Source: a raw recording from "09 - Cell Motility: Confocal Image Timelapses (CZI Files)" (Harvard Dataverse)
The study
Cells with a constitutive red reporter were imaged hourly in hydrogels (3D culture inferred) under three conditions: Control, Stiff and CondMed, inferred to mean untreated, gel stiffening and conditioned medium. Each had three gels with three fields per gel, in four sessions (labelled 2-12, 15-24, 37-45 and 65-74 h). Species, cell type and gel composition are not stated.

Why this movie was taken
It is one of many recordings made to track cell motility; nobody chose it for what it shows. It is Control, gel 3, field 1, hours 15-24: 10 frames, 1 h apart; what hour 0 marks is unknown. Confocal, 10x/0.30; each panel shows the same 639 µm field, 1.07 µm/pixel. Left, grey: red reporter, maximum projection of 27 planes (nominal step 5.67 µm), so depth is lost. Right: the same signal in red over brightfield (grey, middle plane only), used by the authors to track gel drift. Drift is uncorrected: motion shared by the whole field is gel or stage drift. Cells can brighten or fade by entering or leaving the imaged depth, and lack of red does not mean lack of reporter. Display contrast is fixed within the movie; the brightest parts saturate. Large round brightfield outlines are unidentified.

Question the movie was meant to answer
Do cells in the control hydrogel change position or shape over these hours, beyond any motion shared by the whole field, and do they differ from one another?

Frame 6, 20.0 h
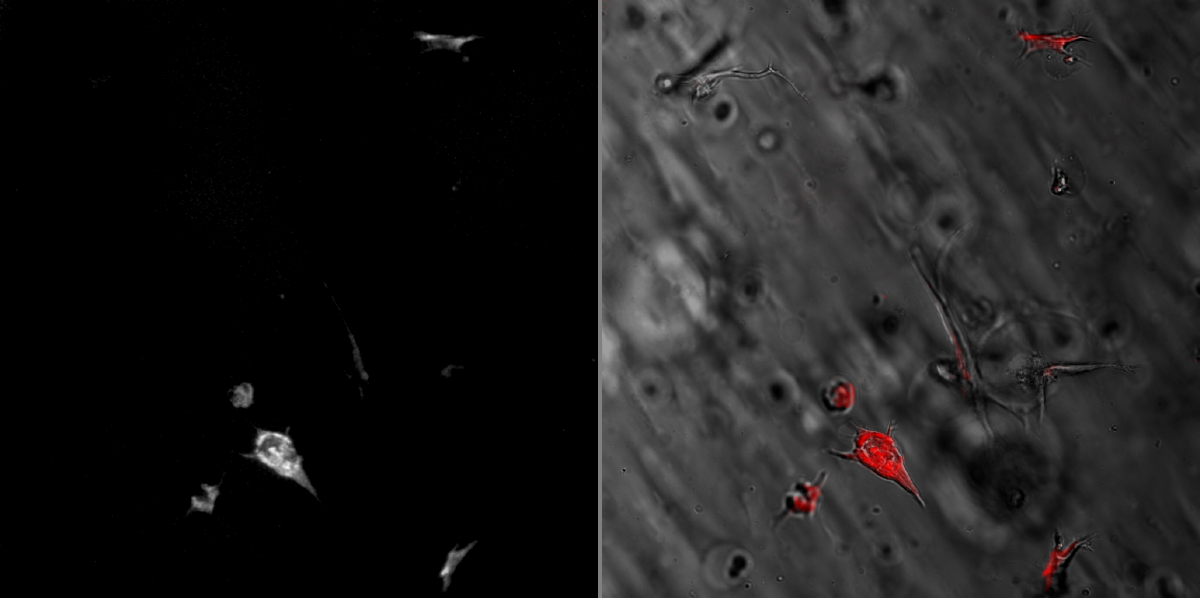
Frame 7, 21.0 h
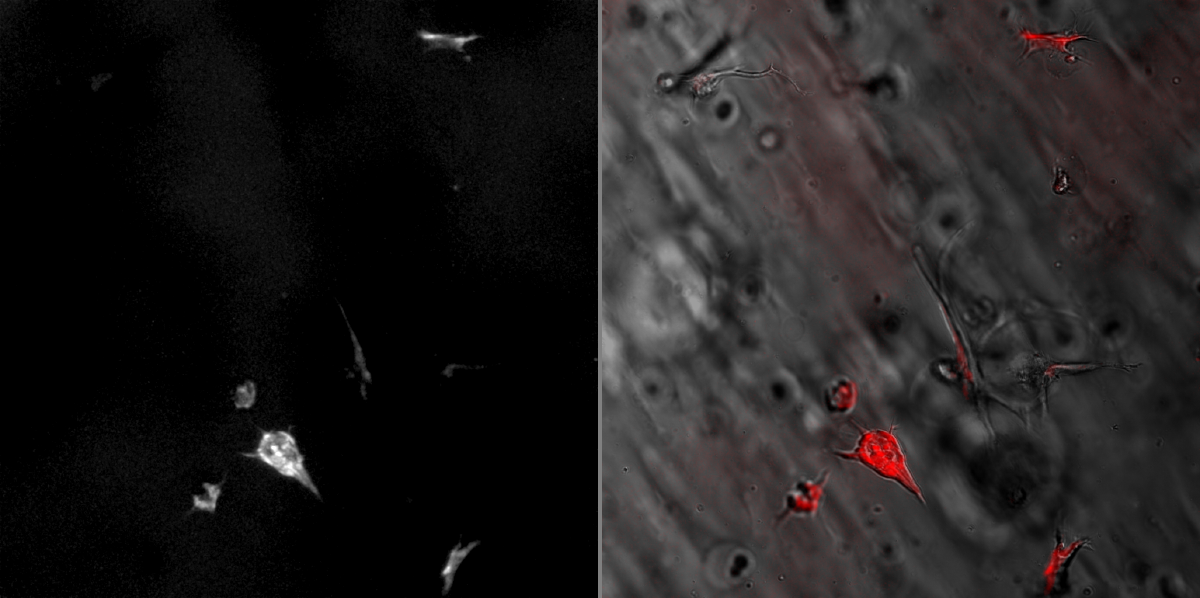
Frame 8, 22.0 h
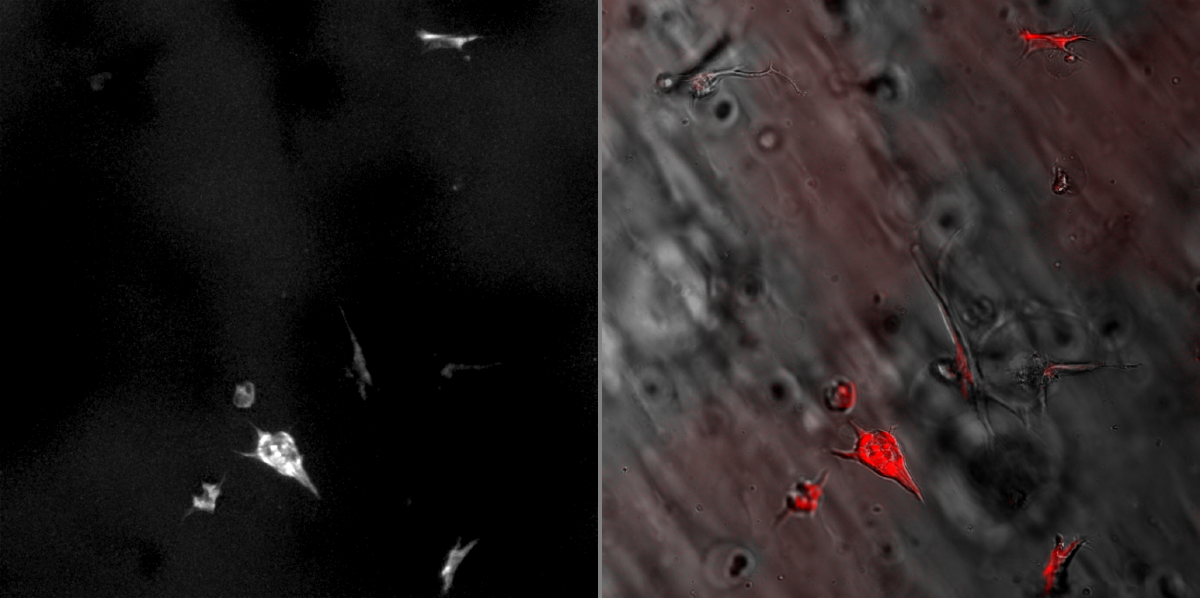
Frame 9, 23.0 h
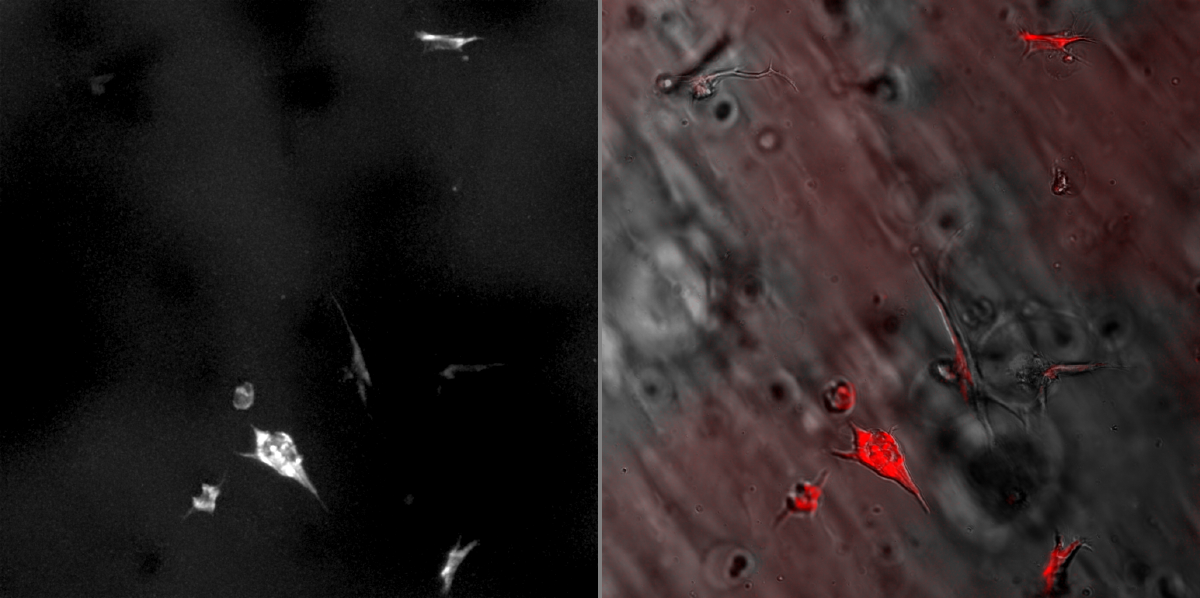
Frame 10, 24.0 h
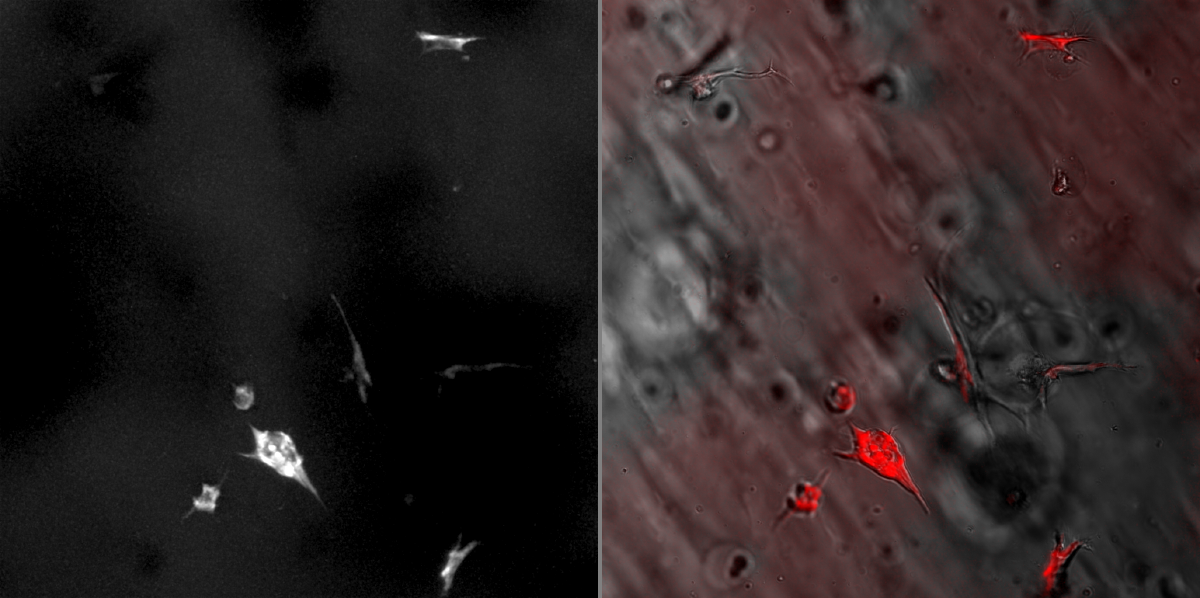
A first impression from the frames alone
Reporter advances for four hours along an arm that had already been built, while the body stays put. Seen: from 21 to 24 h the reporter-filled part of the arm lengthens every hour, with only a small gain at 23 h. The brightfield tip was already near its full extent by 19 h. At 24 h the brightest patch lies further out and the body dims slightly, although most cells brighten by less than a tenth. At 16 h the body was about as bright and the arm beyond its base nearly empty, so easier detection is a poor full explanation. Known: in 3D matrices, thin protrusions can precede bulk transfer of cytoplasm or nucleus. Inference: this may be a two-step movement, a probing arm first and cytoplasm loading later, possibly just before translocation. An arm tilting toward better-imaged depth remains possible.

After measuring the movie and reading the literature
Red signal moves along an already visible arm
In one cell, red signal spread outward over about four hours along an arm that brightfield had shown hours earlier, by more than the whole-field brightening explains, but flattened hourly images cannot show whether the arm was that cell's own or a neighbour's.

The tests that would settle the cause could not be run: no z-stack, membrane marker or later session was available. The claim rests on one cell; 0 of 5 other movies gave a clear repeat, in a search that was incomplete.

This dim cell sits at the edge of a cluster and appears to have one long arm. Brightfield shows the arm from the first frame, about 50 µm of spindle and a fine tip. Until 20 h red is confined to the base; over the next four hours it spreads outward. The share of detected red beyond mid-arm goes from under 1% to 7, 11, 18 and 35%. In the last hour body and proximal arm lose signal while the distal arm gains five-fold.

The first reader understated one hazard. Most labelled objects brighten 1.6- to 3.9-fold between 20 and 24 h, just when the arm fills, and the display clips faint signal. I compared the arm with equally bright patches of four other cells. At 23 h every control patch had at least 0.70 of its 24-h brightness; the distal arm had 0.20. At 22 h it had 0.08 against a minimum of 0.28. Earlier dim frames do not discriminate, except 16 h. The change in projected pattern is therefore real, though its apparent onset is partly detection.

Projection could still have shaped it. A maximum projection records the brightest plane, not total signal, so a tilt or lifted shadow could add distal brightness. The brightfield tip was faint at 23 h and clear at 24 h, and the cell's total rose 17% where others rose 1-4%; both count against simple transfer. Against tilt alone, the tip was clear at 22 h with little red, the spindle is sharp in the middle plane, and the proximal arm fell as its neighbour rose.

The two-step idea, probing arm first and cytoplasm later, is untested. A soluble reporter should cross an open arm of this size in minutes (established knowledge), so hours of emptiness beside a bright body suggest that this is not one open compartment. The arm may belong partly to an unlabelled or dim neighbour, and the red ribbon is narrower than the arm. Yet no such owner was identified, red follows the midline, and the arm thickens slightly, which fits loading of its own arm. The two readings are nearly equal.

The nearest opened paper, PMC6089916, already reports mass influx into the leading protrusions of cells in 3D collagen; PMC3857815 describes extension before body transfer in synthetic gel. What remains new is only an hours-long lag in one cell, of unknown cause. The record does not mention it.

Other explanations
1. Shared brightening lifts a constant dim arm above the black level: about 3% as the full explanation. For: most objects brighten 1.6- to 3.9-fold and haze rises. Against: at 22 and 23 h the distal arm is below every brightness-matched patch of 4 cells, and the proximal arm falls in the last hour. It probably exaggerates the onset at 20-21 h.
2. Arm tilts, changes depth or is less shadowed: about 13%. For: no z-stack; the brightfield tip is faint at 23 h and clear again at 24 h, just when the distal red jumps; total signal rises 17%. Against: red is a maximum projection over about 147 µm and the spindle is sharp in the middle plane, so it is well inside the stack; at 22 h the tip is clear yet distal red is 0.08 of its 24-h value; at 16 h the spindle is sharp and body ratio 1.25 yet distal red is 0.
3. A second dim labelled cell overlapping or arriving: about 9%. For: outer patch separated from the body by a dip; total signal rises. Against: outward sequence starting from the body side.
4. Repeated frames, saturation, xy drift: no evidence.

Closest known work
Nearest: PMC6089916 (opened in passages): quantitative phase imaging of fibrosarcoma cells in 3D collagen; leading protrusions carry more mass than side or retracting ones, with a large influx of mass into the leading edge. Same: material moves into a leading protrusion. Differs: intrinsic mass rather than reporter, collagen, no hours-long empty arm in the passages read. Left as new: only the hours-long lag between a brightfield arm and its red signal, in 1 cell, cause unknown.
PMC3857815 (opened in passages): fibroblasts in synthetic PEG gel extend, attach, translocate the body, release the rear. Same order, synthetic gel; no reporter loading described in passages read.
PMC6158345 (opened in passages): review; pseudopods through matrix pores, nucleus translocation a critical step. General scheme only.
PMC7480866 (not opened, abstract opening only): model of finger-like protrusion, adhesion, then pulling the body. Theory.

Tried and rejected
Whole-field correlation was not used for lateral shift (red and brightfield estimates disagreed); local brightfield was used. Linear gain fits differed between cells because of the black-level clip, so brightness-matched patches were used. Brightfield edges beyond x~495 were too noisy. The repeat screen also flags cells that move or change shape. A search for migration along another cell's protrusion found nothing close, so the favoured explanation (a) has no precedent opened here.

